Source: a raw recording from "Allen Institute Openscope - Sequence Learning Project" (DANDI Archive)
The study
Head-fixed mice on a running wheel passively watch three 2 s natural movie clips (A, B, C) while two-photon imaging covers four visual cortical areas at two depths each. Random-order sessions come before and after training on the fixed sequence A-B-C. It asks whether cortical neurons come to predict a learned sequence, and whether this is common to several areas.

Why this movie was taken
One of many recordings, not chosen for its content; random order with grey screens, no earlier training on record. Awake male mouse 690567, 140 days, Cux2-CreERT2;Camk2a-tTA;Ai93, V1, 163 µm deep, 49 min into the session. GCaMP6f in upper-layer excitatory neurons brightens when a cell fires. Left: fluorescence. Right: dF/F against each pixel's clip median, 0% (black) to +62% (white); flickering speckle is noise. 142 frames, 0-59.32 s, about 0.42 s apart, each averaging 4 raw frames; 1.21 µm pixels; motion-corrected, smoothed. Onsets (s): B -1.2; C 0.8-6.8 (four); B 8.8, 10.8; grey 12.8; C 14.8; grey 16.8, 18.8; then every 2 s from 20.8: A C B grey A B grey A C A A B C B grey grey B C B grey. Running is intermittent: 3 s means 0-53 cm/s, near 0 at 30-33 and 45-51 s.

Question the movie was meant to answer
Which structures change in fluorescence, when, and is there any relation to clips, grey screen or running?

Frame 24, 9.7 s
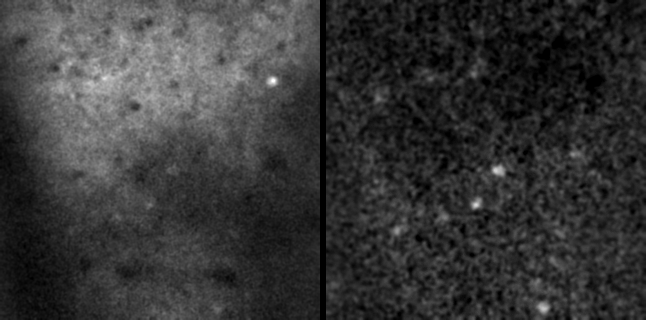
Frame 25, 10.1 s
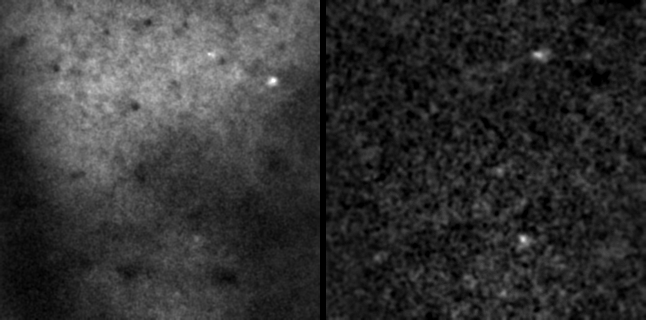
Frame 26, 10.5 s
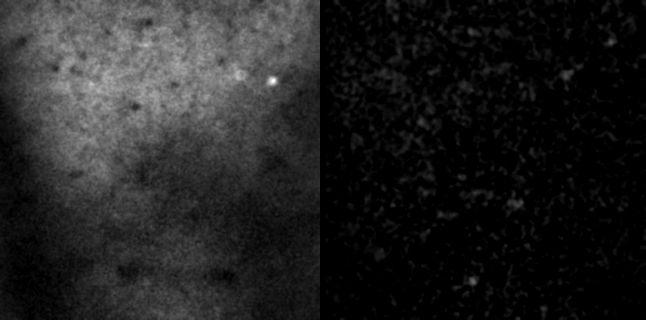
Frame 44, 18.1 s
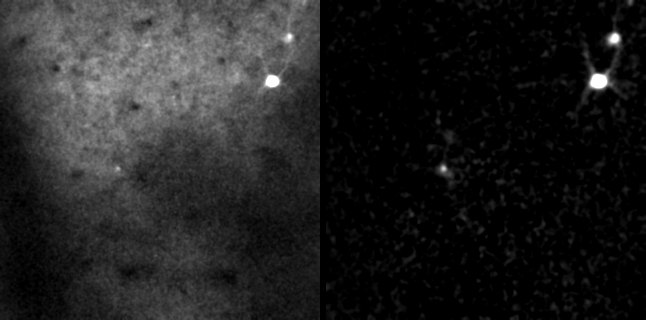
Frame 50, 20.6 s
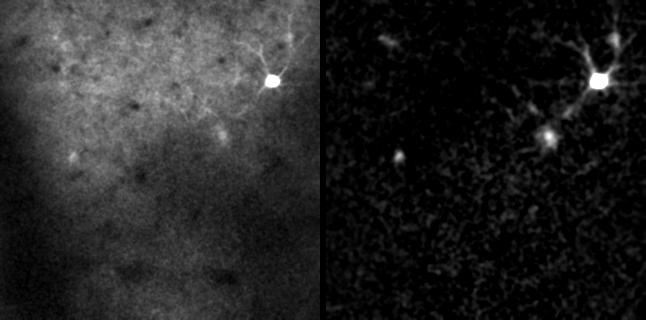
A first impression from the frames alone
A small ensemble appears to recur cell for cell 48 s later, 0.8-0.9 s into B. Seen: weak spots at 57.6 s (0.8 s into B) fall, by eye, on the same three places as spots at 9.7 s (0.9 s into B). The same lower neuron then flares at 10.1 and 58.1 s, 1.3 s into each B. My notes called the 9.7 s set non-recurring and the 57.6 s spots weak candidates, so this may be an overlooked repeat of a short cell sequence. Both Bs followed C. Inference: the same movie features in the same preceding context may recruit the same chain with variable strength. Main doubt: added background light at this delay could reveal a fixed pattern in dim tissue.

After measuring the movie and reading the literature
Movie clip re-fires some of the same neurons
When the same two-second film clip returned 48 seconds later, some but not all of the same spots in mouse visual cortex lit up at the same moments, and four of ten measured spots favoured that clip again the next day, as expected from ordinary, unreliable responses to moments of a film.

Against the finding first: this is not a cell-for-cell replay. Of eight sites active at 9.7 s, two are clear at 57.6 s, two marginal and four silent. The proposed test over the full session, split by preceding clip, could not be run.

What is real: the peaks at the reader's three sites coincide within about 4 px in the two Bs, and the lower neuron (10.7 and 14.1 SD) and an unlisted upper-right site (13.0 and 8.2 SD) follow at 1.3 s both times. Control regions stay near 3 SD. The reader's main doubt, background light, is fair, since the field is 7-9% brighter. But bright frames outside B leave these sites flat, and motion is at most 0.2 px.

The pair is not special. Each cell answers its own subset of Bs: lower 5 of 9, upper-right 6 of 9. All 30 ROI-frames above 4 SD fall in B, 20 of 20 outside the frames that defined the ROIs. Without the ROI-defining trial, 4 of 10 sites are B-selective after correction; upper-middle and right, the two clearest early repeats, are not.

The strongest test is the next day's recording, which shows the same field. Five of ten sites are B-selective at the same latency, four on both days. Upper-middle and right do not return. Cross-day similarity for B (0.041 against 0.008) vanishes when the field is misaligned and against the other four recordings. Clip-locked similarity appears in all six recordings, from three mice.

A role for the preceding C is unsupported: lower also fires after A, B or grey; responses after C are not larger (p=0.90, n=19); same-predecessor pairs are no more alike in this mouse's V1 movies. Two other movies lean slightly the other way on 13-14 pairs, so weak context effects remain possible.

Early and late strengths covary (partial r 0.55, n=17), but not on day 1 alone and for none of five individual early cells; late strength follows field brightness on day 1. A chain is not shown. Shared gain, arousal or eye position, all unmeasured or untested here, would do.

Seen: clip- and time-locked, unreliable transients at fixed places. Inferred: visual tuning as the cause. Time-precise, stochastic episodes with unstable gain are published for mouse V1 movies, as is dependence on arousal. What remains is one more example, with short shuffled clips. No paper on this dataset was found.

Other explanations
1) Fixed pattern revealed by background light (about 2%): local subtraction, about 570 control ROIs and bright non-B frames speak against it. Against my reading: the late-cell strength does follow whole-field brightness (rho 0.83 over 9 day-1 Bs... computed on the 8 with early frames; 0.47, p=0.17 next day), read as shared evoked drive, which is inferred.
2) Chance overlap (about 3% overall, about 20% for upper-middle and right alone): 3 matches occur in 1.8% of distant frame pairs.
3) Motion (under 1%): at most 0.2 px in these frames; z-motion was not measurable directly, but would not select clip phases.
4) C-before-B gating (about 5%): not supported; B at 46.8 s also followed C and recruited none of the ten sites. The full-session test by predecessor could not be run.
5) Internal chain on top of stimulus locking (about 7%): early and late strengths covary (rho 0.63; partial r 0.55, p=0.02, n=17), but 0 of 5 early cells predicts late ones individually (p 0.16-0.66), day 1 alone is not significant (rho 0.46, p=0.29), and lower/upper-right coupling weakens to r 0.31, p=0.21 with covariates. Shared gain or eye position suffices.

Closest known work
Nearest: PMC8397750 (opened, passages): mouse V1 L2/3, repeated natural movies; sparse 'episodes' precise in time, stochastic across trials, unstable in gain across sessions. Same phenomenon. Differs: GCaMP6s, looped movie, weekly sessions; here short clips in shuffled order. What is left as new: only that this was seen for 2 s clips with varying predecessors in one field over two days.
PMC8397766 (opened, passages): mouse V1, 30 s movie, response peaks gained and lost over weeks; same kind of kept-and-lost sites.
PMC9481246 (opened, passages): similarity between movie repeats depends on arousal; fits trial-wide strength variation; Neuropixels.
PMC10849505 (opened, passages): V1 L2/3 trained grating sequences; context is learned, unlike here.
PMC7018721 (not opened): sparse, variable, reliable natural-image ensembles. PMC5519560 (not opened): visually driven neuropil.

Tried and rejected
Not runnable: full session split by predecessor; eye and pupil covariates; z-motion; latency finer than 0.42 s.
Frame-pair peak matching alone is weak (1.8% of distant pairs do as well); whole-frame correlation puts 24/138 at the 99.2th and 25/139 at the 99.7th percentile.
Immediate-repeat suppression (B at 10.8 s was nearly blank) rejected: next-day B-after-B trials respond (bottom 9.7, 7.7; lower 7.6 SD).
Running as sole gate rejected: B at 30.8 s, 0 cm/s, drives bottom 11.2 and upper-right 8.3 SD; late cells vs running rho 0.36, p=0.12.
Projection/averaging: frames average 4 raw frames and are smoothed, and dF/F uses the clip median; I used the left panel with my own local subtraction. Averaging blurs timing and merges neighbours but cannot place transients in one clip on two days.
Grey also shows same-phase similarity in most movies, perhaps offset responses; not pursued. In rec_16015604 the near-zero cross-mouse values are the expected negative.

